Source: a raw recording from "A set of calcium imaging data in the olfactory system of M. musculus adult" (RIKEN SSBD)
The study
In vivo two-photon GCaMP imaging of sensory neuron cell bodies, their axon terminals in olfactory bulb glomeruli, and mitral/tufted cells. The collection was made to compare activity during nasal airflow (natural breathing, artificial sniffing or continuous flow) and during odors at several dilutions.

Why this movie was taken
It is one recording of many, not chosen for its content, so it may be uneventful. A living, tracheotomized adult mouse; GCaMP3 in mitral/tufted cells of the olfactory bulb (dendrites in glomeruli, inferred). Odor: beta-citronellol, 1:100 (dilution inferred from the file name). Artificial sniffing, one cycle per 0.6 s (inferred). Stimulus times are not recorded; onset near 55 s is inferred from sampled trials of the series. Both panels show the same 509 x 509 µm field, 1.99 µm per pixel. Left: fluorescence, gray, lightly smoothed. Right: dF/F against the mean of 48-53 s, blurred; black no change, red +30%, yellow +80%, white +150% or more, blue -25%, cyan -50%. 88 frames, 0.429 s apart, 3-frame running mean, 39.9 to 77.3 s of an 81 s recording. No motion or bleaching correction; sniffs are not resolved, and fast flicker or banding may be aliasing.

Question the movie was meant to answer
Does mitral/tufted cell fluorescence change around the inferred odor time, and if so where, when and in which direction?

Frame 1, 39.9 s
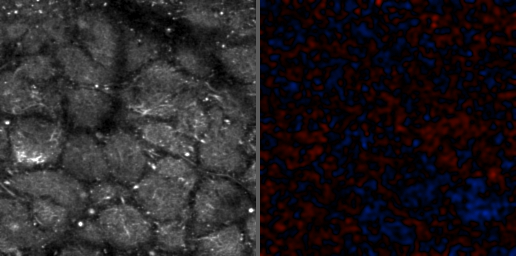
Mitral and tufted cells, the bulb's output neurons, are resting between odors here, with GCaMP3 reporting calcium in what are probably their apical dendritic tufts. The tufts pack into glomeruli, the rounded compartments roughly 70-110 µm across, separated by dimmer borders where few labelled dendrites run. Brighter strands inside several glomeruli are probably dendrite branches, and thin processes also run between them.

From other work, each glomerulus collects axons from sensory neurons expressing one odorant receptor. Their glutamate depolarizes the tufts, and calcium enters through NMDA receptors and voltage-gated channels. Periglomerular and granule cells provide inhibition, so an odor can excite some glomeruli and suppress others. Artificial sniffing keeps air moving through the nose and can itself drive activity. The experiment will ask which glomeruli beta-citronellol recruits or suppresses.

About 15 s before the inferred odor, no glomerulus is strongly active. Most of the field shows only fine-grained noise, but one glomerulus and some neighbours sit modestly below their later 48-53 s reference, while an adjacent cluster sits slightly above it. Because these patches cover whole glomerulus-sized areas, they may reflect spontaneous or airflow-driven fluctuations in shared input, though slow drift or aliased sniffing could produce them too.

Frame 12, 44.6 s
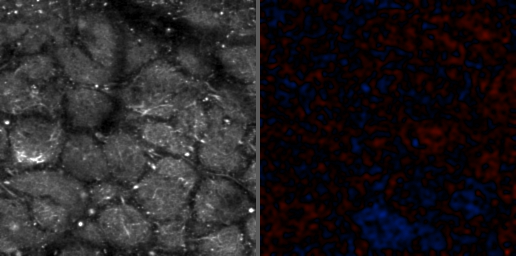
The mitral and tufted cells are still in their resting state, with small calcium fluctuations around baseline in a few glomeruli and no sustained response. The glomerulus that was below its reference at 39.9 s rose about 8% above it by 40.8 s, relaxed, rose weakly again near 43.8 s and is now slightly below. A small glomerulus nearby rose about 10% at the same time and, after a brief sag, stayed raised until about 43 s. It and its larger neighbour, the one with the branching dendrite, now sit about 5% below reference. Averaged over a glomerulus, all these swings stay within roughly 10%.

The rapid reversals make the slow drift suggested earlier an unlikely cause. Because each swing fills a glomerulus and neighbours differ, its tufts probably share changing receptor-neuron input or local inhibition. Airflow may drive this, since in other work a minority of tufted cells respond to inhaled clean air (PMC6597857), but aliased sniffing could distort the timing. A later odor response must therefore outlast or exceed these fluctuations.

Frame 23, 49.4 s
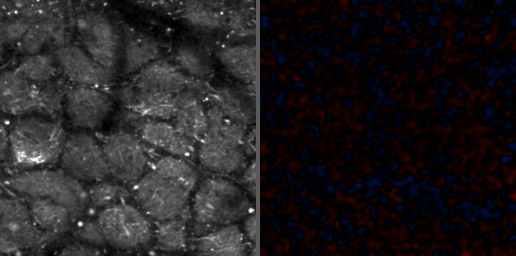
The mitral and tufted cells are still in their resting state, with weak, glomerulus-specific calcium fluctuations and no sustained response. In the glomerulus with the branching dendrite, tuft calcium recovers from its dip by about 46.3 s, holds about 4% above reference from 46.8 to 48.1 s, then settles near baseline. At 47.2 s the rise fills the glomerulus up to its edge, while the small neighbour that dipped with it at 44.6 s reaches its lowest point, about 8% below reference, before recovering at 47.6 s. The two therefore do not always move together, which fits separate receptor-neuron inputs or local inhibition better than whole-field movement.

A faint, widespread decrease of about 1% around 46.8-47.2 s crosses glomerular borders; it could be shared airflow-related activity, aliased sniffing or slight tissue movement. The quiet at 49.4 s is not evidence that activity stopped, because this moment lies inside the 48-53 s reference, which pulls the values toward zero. No odor-like recruitment is visible yet.

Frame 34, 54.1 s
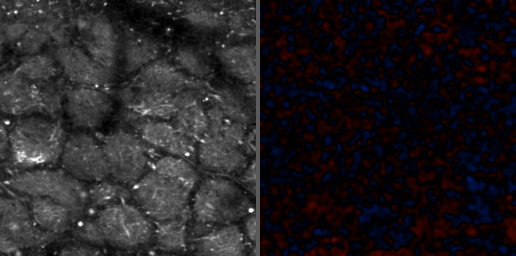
The mitral and tufted cells are still resting just before the inferred odor time, with small calcium swings confined to individual glomeruli. In the glomerulus with the branching dendrite, tuft calcium dips about 5% by 51.9 s, stays below reference through 53.7 s, then largely recovers by 54.1 s. A glomerulus further along the same row, at its end, rises slightly at 51.1 s and falls about 3% below reference by 51.9 s; part of it is still slightly low at 54.1 s.

Two small compartments flanking the branching-dendrite glomerulus rise by 5-7% around 53.2 s while it is still low, which again shows that neighbouring tufts can move apart. Its small neighbour on the end-of-row side stays near baseline then and only starts to rise at 54.1 s. Separate receptor-neuron input or local inhibition probably explains this, though aliased sniffing could shape the timing. The simultaneous dip in two separated glomeruli may reflect a shared airflow influence.

These dips precede the inferred onset and mostly reverse, so they are not convincing odor suppression. No glomerulus yet shows a strong, lasting response.

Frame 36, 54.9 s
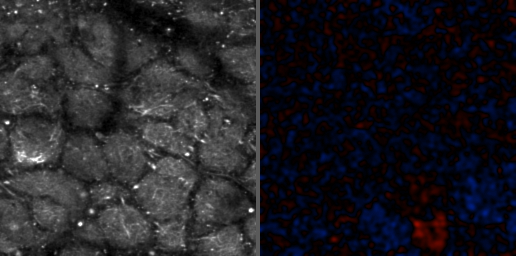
Mitral and tufted cells still show only small, glomerulus-specific calcium swings, now right at the inferred odor time. In the small neighbour of the branching-dendrite glomerulus, tuft calcium climbs steadily from 54.1 to 54.9 s, reaching about 7% above reference and filling the compartment to its edge. The larger glomerulus bordering it on the other side rises only weakly and patchily. Over the same interval calcium falls about 4-5% below reference in the branching-dendrite glomerulus and in the end-of-row one, where the small residual dip at 54.1 s has deepened and spread instead of recovering.

The rise is no larger than the swing of about 10% that this same compartment made near 40.8 s, so it is probably spontaneous or airflow-driven, though early odor-driven receptor-neuron input cannot be excluded. The dips could reflect inhibition through periglomerular or granule cells, or simply weaker airflow-driven input, and they too match earlier swings in size. Persistence or further growth would favour odor. The three-frame averaging also blurs the exact onset.

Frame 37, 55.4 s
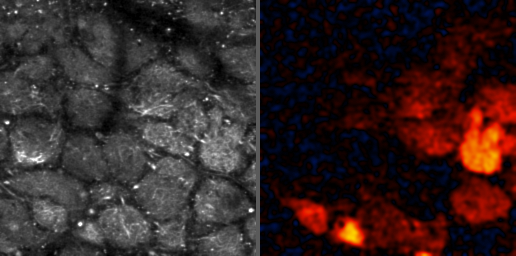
Mitral and tufted cells now respond abruptly in a subset of glomeruli, close to the inferred odor time, so this is probably the onset of the beta-citronellol response. Within one frame, tuft calcium rises to roughly 50-65% above reference in two separated glomeruli: a large one next to the end-of-row glomerulus that had dipped, and a small one on the far side of the branching-dendrite glomerulus. Several others rise by 10-30%, while some directly adjacent glomeruli stay near baseline. Sharp glomerular edges and visible brightening of the tufts argue against tissue movement. Graded recruitment probably reflects different receptor affinities for the odor, shaped by local inhibition; the running mean softens the true speed.

The dips at 54.9 s reversed to increases, so they were not lasting suppression. The small neighbour of the branching-dendrite glomerulus climbs only from about 7% to 11%, so it is at most a weak responder and its earlier rise did not announce a strong one.

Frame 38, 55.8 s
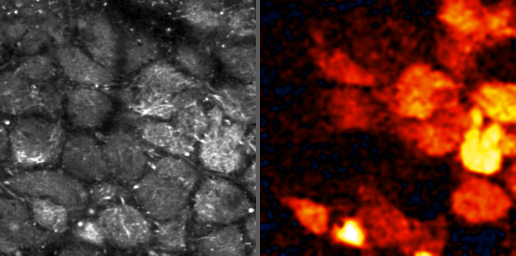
Mitral and tufted cells are recruited in more glomeruli as the probable beta-citronellol response builds. In the two leading glomeruli, tuft calcium climbs further, to about 95% above reference in the large one and about 140% in the small one beside the branching-dendrite glomerulus. A second group joins quickly: the glomerulus crossed by long dendrite strands rises fourfold to about 45%, a cluster at the field's far corner goes from near baseline to a similar level, and another glomerulus bordering the large leader reaches about 65%.

The apparent recruitment order is not a safe guide to latency. Glomeruli lag progressively along one axis of the field toward the far-corner cluster, and not across it, as expected if each slow frame is scanned line by line from that side and catches the far corner before the response begins. Size is more trustworthy: the end-of-row glomerulus has reached about 35% and the branching-dendrite one only about 25%, probably reflecting receptor affinity and local inhibition.

Several glomeruli bordering active ones remain near baseline, so the input is still receptor-specific, not field-wide. No clear suppression is visible. The breadth and continued growth now make a spontaneous swing unlikely.

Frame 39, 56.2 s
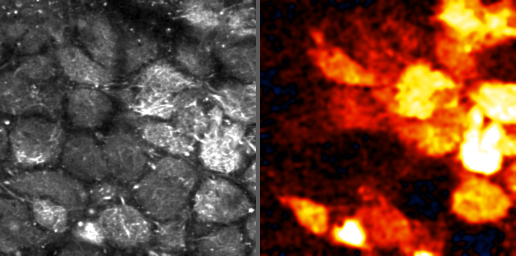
Mitral and tufted cells are still in the rising phase of the probable beta-citronellol response, and calcium is climbing mostly in glomeruli already recruited. In the large leader, tuft calcium reaches the display ceiling of about 150% above reference, joining the small leader, so further growth in either is hidden there. The other active glomerulus bordering the large leader follows at about 125%, and the glomerulus crossed by long strands and the far-corner cluster rise to roughly 90-95%, with visibly brighter tufts. Continuing receptor-neuron glutamate release probably drives this, with calcium accumulating over successive sniffs, though GCaMP3 kinetics and frame averaging also slow the apparent rise.

The end-of-row glomerulus nearly doubles, to about 65%. Beside the strand-crossed glomerulus's bright core, a sharply bounded patch stays near 60%, probably a neighbouring glomerulus or differently driven tufts.

The branching-dendrite glomerulus remains weak at about 35%, and several central glomeruli stay near baseline. Small patches in two quiet glomeruli dip 1-3% below reference; lateral inhibition is possible, but they are within those glomeruli's pre-odor noise.

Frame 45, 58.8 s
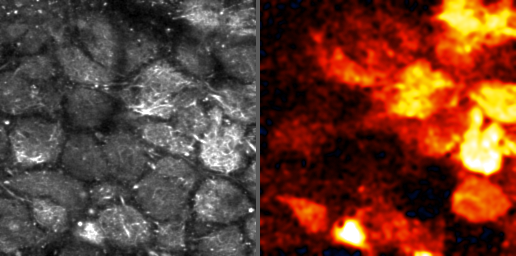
Mitral and tufted cells pass their response peak and begin to decline, each glomerulus on its own time course. Calcium peaks around 56.7-57.1 s in most recruited glomeruli. The end-of-row glomerulus then slides from about 75% to 45%, a loss of about 40%, while the large leader loses about a quarter of its peak and the small leader even less, although it too has begun to dim. Sensory-neuron adaptation, presynaptic inhibition or odor clearance could cause the decline; its uneven pace argues against bleaching.

One round glomerulus beside the strand-crossed one responds only briefly: its roughly 30% rise is halved by 57.1-57.5 s and almost gone by 58.8 s, while the elongated glomerulus bordering it fades gradually. Rapidly recruited local inhibition, or brief weak input, probably cuts this response short. Conversely, a glomerulus with bright strands along one edge rises slowly to about 15% around 58.0-58.4 s and largely persists, perhaps reflecting slower or lower-affinity input.

The slight dips in the two quiet glomeruli fade toward baseline by 58.8 s, so lasting suppression remains unsupported.

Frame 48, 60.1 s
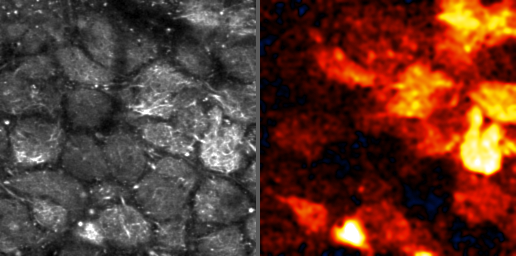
Mitral and tufted cells keep losing calcium at different rates, so the response is becoming concentrated in the strongest glomeruli, above all the two leaders. In the end-of-row glomerulus, tuft calcium falls fastest, from about 45% to 28% above reference by 59.7 s, then slows near 25%. The strand-crossed glomerulus drops more gradually, from about 70% to 55%, while the large leader bordering the end-of-row glomerulus loses less than a tenth and the small leader stays at the display ceiling.

This contrast between neighbours argues against a uniform loss of drive. Receptor-neuron adaptation or local inhibition could differ between glomeruli; other work places adaptation in the receptor neurons (PMC4585128) or within the bulb (PMC8474650), depending on the stimulus. Falling odor is also possible if the leaders' receptors bind it more tightly and remain near saturation.

In the quiet glomerulus beside the end-of-row one, scattered dips merge into a patch between 59.2 and 60.1 s, but averaged over its centre the change is only about 1%, well inside its pre-odor fluctuations. It is not evidence of lateral inhibition.

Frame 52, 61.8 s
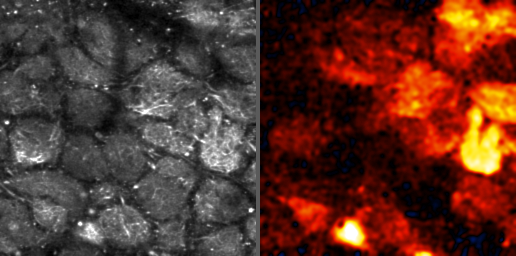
Mitral and tufted cells continue a slow, uneven decay, with no new recruitment. Tuft calcium in the large leader now falls clearly, from about 115% to 95% above reference. The small leader's core is still about at the display ceiling, but its tuft fluorescence has visibly dimmed, so it is declining too. The strand-crossed glomerulus slips from about 55% to 40%, and the elongated glomerulus bordering it fades further. The end-of-row glomerulus stays near 20-25%, so its fast early loss has given way to a plateau.

A fast loss followed by a plateau fits partial receptor-neuron adaptation or presynaptic inhibition with some odor still present. Lingering odor after the stimulus ended is also possible, and GCaMP3's decay alone is probably too fast to explain seconds of sustained signal.

The faint below-reference patch in the quiet glomerulus beside the end-of-row one shrinks and breaks up by 61.8 s, so there is still no lasting inhibition to explain. A similar dip in the glomerulus below the end-of-row one comes and goes within a few percent.

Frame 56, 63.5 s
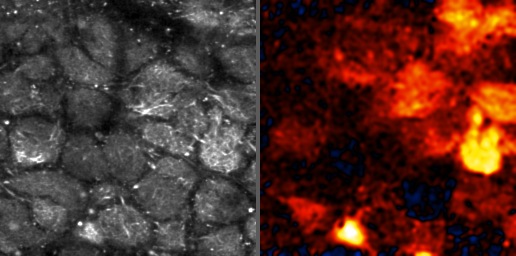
Mitral and tufted cells continue the slow decay of the response, and the strongest glomeruli now share in it visibly. The small leader's core slips below the display ceiling, to about 135% above reference, while the large leader falls from about 93% to 80%. The end-of-row glomerulus holds its plateau near 20% through 63.1 s, then drops to about 13%, so that plateau was not stable. Waning receptor-neuron drive could explain all three, at different rates.

The small neighbour of the branching-dendrite glomerulus behaves differently: its tuft calcium swings up from about 7% to 17% by 63.1 s while the others fall. That independent rise resembles its pre-odor fluctuations and suggests a changing local input on top of any odor response.

In the quiet glomerulus beside the end-of-row one, scattered dips merge again by 63.5 s, but the centre is only about 2-3% below reference, no deeper than its pre-odor swings. Lateral inhibition, reduced airflow-driven input and noise cannot be separated at this size.

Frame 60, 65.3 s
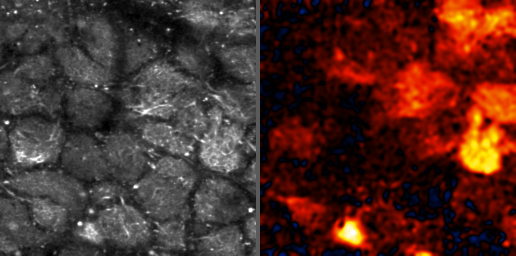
Mitral and tufted cells continue the slow decay of the probable beta-citronellol response, with no new recruitment and no abrupt step that would mark odor offset. Tuft calcium slips to about 33% above reference in the strand-crossed glomerulus, about 70% in the large leader and a little under 50% in the active glomerulus bordering it. The small leader's core is still far the strongest, near 130%. Decay this gradual, nearly ten seconds after onset, probably reflects receptor-neuron drive tapering as the odor clears or the neurons adapt, rather than a sudden loss of input.

The glomerulus with bright strands along one edge does not follow this decline: its weak rise of about 12% persists, consistent with its own receptor input, though it is close in size to spontaneous swings elsewhere.

In the quiet glomerulus beside the end-of-row one, the slight decrease breaks into scattered patches from 64.4 s and returns to baseline. This reversal resembles the pre-odor fluctuations, so sustained lateral inhibition there remains unsupported.

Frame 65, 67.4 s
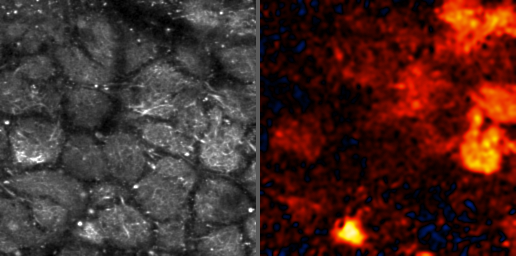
Mitral and tufted cells keep losing calcium gradually, and the weaker responses are now approaching rest. In the strand-crossed glomerulus, tuft calcium falls from about 33% to 24% above reference, fading toward its margins while a central core stays higher. The elongated glomerulus bordering it is down to about 11% and the end-of-row glomerulus to about 5% by 67.4 s. The large leader slips to roughly 55%, and the small leader's core drops from about 130% to 105%.

Even the strongest glomerulus is therefore declining, which fits receptor-neuron drive waning through odor clearance or adaptation. Strong glomeruli remaining active longest may reflect higher-affinity receptors, or simply their higher starting point. The glomerulus with bright strands along one edge still holds about 13%, so the loss is not uniform bleaching.

The quiet glomerulus's dip is gone, while the small neighbour of the branching-dendrite glomerulus falls 2-3% below reference from about 67.0 s. Such shifting, weak dips look more like baseline fluctuation than sustained lateral inhibition.

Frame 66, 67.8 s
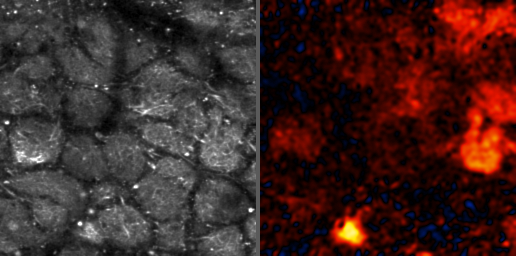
Mitral and tufted cells in most active glomeruli lose calcium together and faster than before, interrupting the slow, uneven decay. Within one frame, tuft calcium in the large leader falls from about 55% to 40% above reference. The active glomerulus bordering it and the far-corner cluster drop from about 44% to 28%, and the strand-crossed glomerulus slips to about 15%. The small leader's core loses about a tenth and remains by far the strongest, while the glomerulus with bright strands along one edge loses only a little.

Such a synchronous fall suggests a shared cause, probably a step down in odor or airflow-driven receptor-neuron input. Glomeruli that did not respond hold steady within about 2%, so the drop follows the odor-excited tufts and is not a field-wide change such as bleaching, focus loss or tissue movement. If the loss persists, it would favour odor clearance; a rebound would favour airflow fluctuation.

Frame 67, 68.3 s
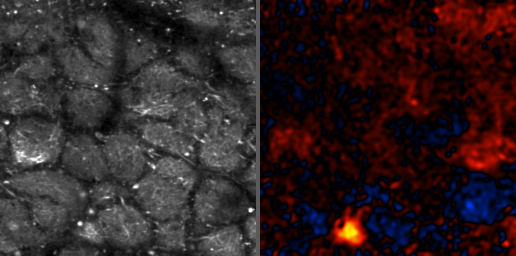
Mitral and tufted cells lose most of their remaining excitation, and some glomeruli now fall below rest, so the odor has probably ended. The loss that began at 67.8 s continues rather than rebounding: tuft calcium in the large leader falls from about 40% to 15% above reference, and the active glomerulus bordering it and the far-corner cluster fall by half or more. The three-frame averaging may be spreading one sharp drop over both frames.

The end-of-row glomerulus, excited to about 75% earlier, drops to roughly 8% below reference almost up to its edge, while weaker dips of 2-4% appear in the branching-dendrite glomerulus, in the one on the far side of the small leader and in a compartment between the strand-crossed glomerulus and the large leader. All four had been excited by the odor. This resembles an off-response: inhibition outlasting receptor-neuron input, or hyperpolarization after firing. Adapted receptor neurons giving less airflow-driven input is also possible.

The small leader shares the fall, its core dropping from about 95% to 70%, but stays strongly active; lingering odor at high-affinity receptors could sustain it.

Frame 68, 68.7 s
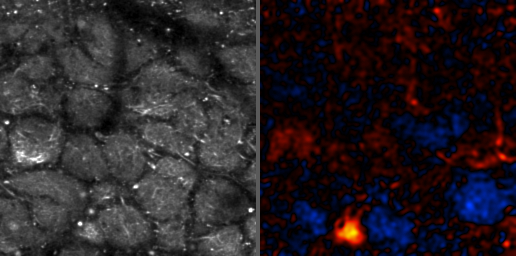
Mitral and tufted cells finish dropping out of the excited state, and calcium below rest becomes more distinctly glomerular. In the large leader, tuft calcium falls from about 15% to 6% above reference, and the far-corner cluster nearly reaches baseline. Three successive falling frames are what one abrupt loss of input would become after the three-frame averaging, so a sharp odor offset is still the likeliest cause.

The decrease now nearly fills the end-of-row glomerulus, at about 12% below reference, and patches merge in the compartment beside the strand-crossed glomerulus. Compartments on both sides of the small leader, including the branching-dendrite glomerulus, dip to about 8-9% while its core stays at about 60%. Lateral inhibition from the small leader could contribute there. But glomeruli that never responded stay at or slightly above reference, so the dips follow earlier excitation, which favours post-excitatory hyperpolarization, feedback inhibition or lost receptor-neuron drive over inhibition of bystanders.

As the large leader's diffuse tuft signal fades, thin strands and spots at its edge stay raised, perhaps individual dendrites that keep firing or clear calcium more slowly.

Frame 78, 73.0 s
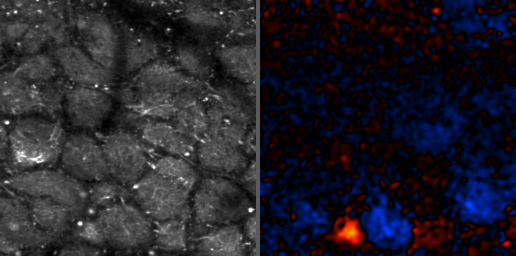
Mitral and tufted cells settle into a post-odor state in which the diffuse excitation is nearly gone but several glomeruli stay below rest for over four seconds. The small leader decays gradually, its core falling to about 45% above reference, and the glomerulus with bright strands along one edge finally reaches baseline around 71-72 s. Calcium in the branching-dendrite glomerulus drops further, to roughly 14% below reference, while the end-of-row glomerulus holds near 12% and the one across the small leader near 9%. Longer-lasting inhibition or reduced receptor-neuron input could sustain these levels. By 73.0 s the branching-dendrite glomerulus's small neighbour swings from a 10% dip to a 7% rise, resembling its pre-odor fluctuations.

At the large leader's edge, a thin process and spot strengthen through 70.9 s as the surrounding tuft quiets, then vanish by 72.1 s. Slow clearance alone fits poorly with that growth; this was probably continued activity in one or a few dendrites. The same process also outlasts the odor in repeat trials of this field, and the surrounding structures stay in place, which makes a focus shift unlikely.

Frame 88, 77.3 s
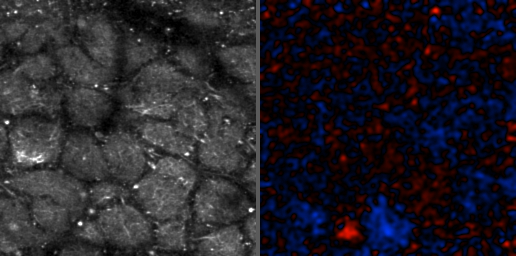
Mitral and tufted cells are returning to rest glomerulus by glomerulus, with no second field-wide response. The end-of-row glomerulus stays roughly 10-14% below reference through 76.0 s, then largely recovers by 77.3 s, while the branching-dendrite glomerulus remains about 11% low and the one across the small leader about 9% low. Such abrupt, separate recovery fits release from local inhibition or returning airflow-driven input better than bleaching, though a spontaneous upswing is possible. The small leader's core declines gradually to roughly 20%, probably from lingering receptor-neuron drive or slow calcium clearance.

The branching-dendrite glomerulus's small neighbour loses its weak rise, dips around 76.0-76.4 s and returns near baseline, so its swings continue independently of the odor. The thin process at the large leader's edge lights up again from 74.3 s, peaks around 75.2-76.0 s and fades by 76.9 s. A second rise along the same path, while the tissue around it is unchanged, is probably another calcium event in the same dendrite.

Overall, the movie supports selective excitation from about 55 s, a sharp fall near 68 s and weaker decreases afterward in glomeruli that had been excited, whose inhibitory origin remains unproven.

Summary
Mitral and tufted cells extend apical tufts into glomeruli, where, from other work, each compartment receives glutamate from sensory neurons sharing one odorant receptor and local interneurons add inhibition. GCaMP3 reports the resulting tuft calcium.

From 39.9 to about 54.9 s, the cells rested, with glomerulus-sized swings within about 10%. At 55.4 s, tuft calcium rose abruptly in two separated leading glomeruli, and more glomeruli joined by 55.8-56.2 s while several neighbours stayed near baseline. Most responses peaked around 56.7-57.1 s, near or above 150% in the leaders, then decayed at different rates. Waning receptor-neuron drive, through adaptation, presynaptic inhibition or odor clearance, probably explains this decay; other work locates adaptation in the receptor neurons (PMC4585128) or in the bulb (PMC8474650), depending on the stimulus.

At 67.8-68.7 s, most remaining excitation fell together, probably at odor offset. Several previously excited glomeruli then dropped to roughly 7-15% below rest. By 77.3 s most were near baseline, but the small leader was still about 20% raised and the branching-dendrite glomerulus still about 11% low.

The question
Yes, fluctuations aside, fluorescence changes around the inferred odor time, and the main direction is up. The increase starts by 55.4 s, includes the large and small leaders, the strand-crossed glomerulus, the far-corner cluster and about half the field by 56.7 s, and remains selective at 60.1 s. It drops at 67.8-68.7 s.

Decreases are weaker. During excitation, unresponsive glomeruli dip by no more than a few percent, within pre-odor noise. After 68.3 s, clear decreases appear in the end-of-row and branching-dendrite glomeruli, the one across the small leader and a compartment beside the large leader.

The movie answers where, when and in which direction clearly for excitation, but only partly for suppression. Two repeat trials of the same field show the same map, nearly the same onset and offset, and dips in the same glomeruli, so the pattern is tied to the stimulus. Without recorded stimulus times or a blank trial, beta-citronellol itself is not proven to be the cause. Frame averaging and line-by-line scanning prevent a ranking of latencies, and the dF/F ceiling hides the leaders' peaks.

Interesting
The after-dips follow earlier excitation. The four glomeruli that fall clearly below rest had all been excited, while unresponsive ones stay within about 3% of reference, and repeats agree. The dips tend to be larger where calcium fluctuated more before odor, so adapted receptor neurons supplying less ongoing or airflow-driven input is one possibility; feedback inhibition or hyperpolarization is another. I am confident of the pattern, not the cause. Imaging receptor-neuron terminals with airflow on and off, then local GABA-receptor block, would help.

Time courses differ between glomeruli. The round glomerulus loses its 30% response within about two seconds, the end-of-row one fades early, the leaders last, and the bright-strand glomerulus rises slowly and holds. Repeats show the same brief and lasting types, so receptor or circuit identity probably sets them. The apparent order at onset, by contrast, follows the scan and should not be trusted. Faster, sniff-locked imaging across dilutions would test latency.

A thin process acts separately. At the large leader's edge, it strengthens through 70.9 s while the surrounding tuft quiets, vanishes by 72.1 s and lights again at 75-76 s along the same path. It also outlasts the odor in the repeats, so single-dendrite activity is likely, with moderate confidence. Sparse labelling and volumetric imaging would decide.

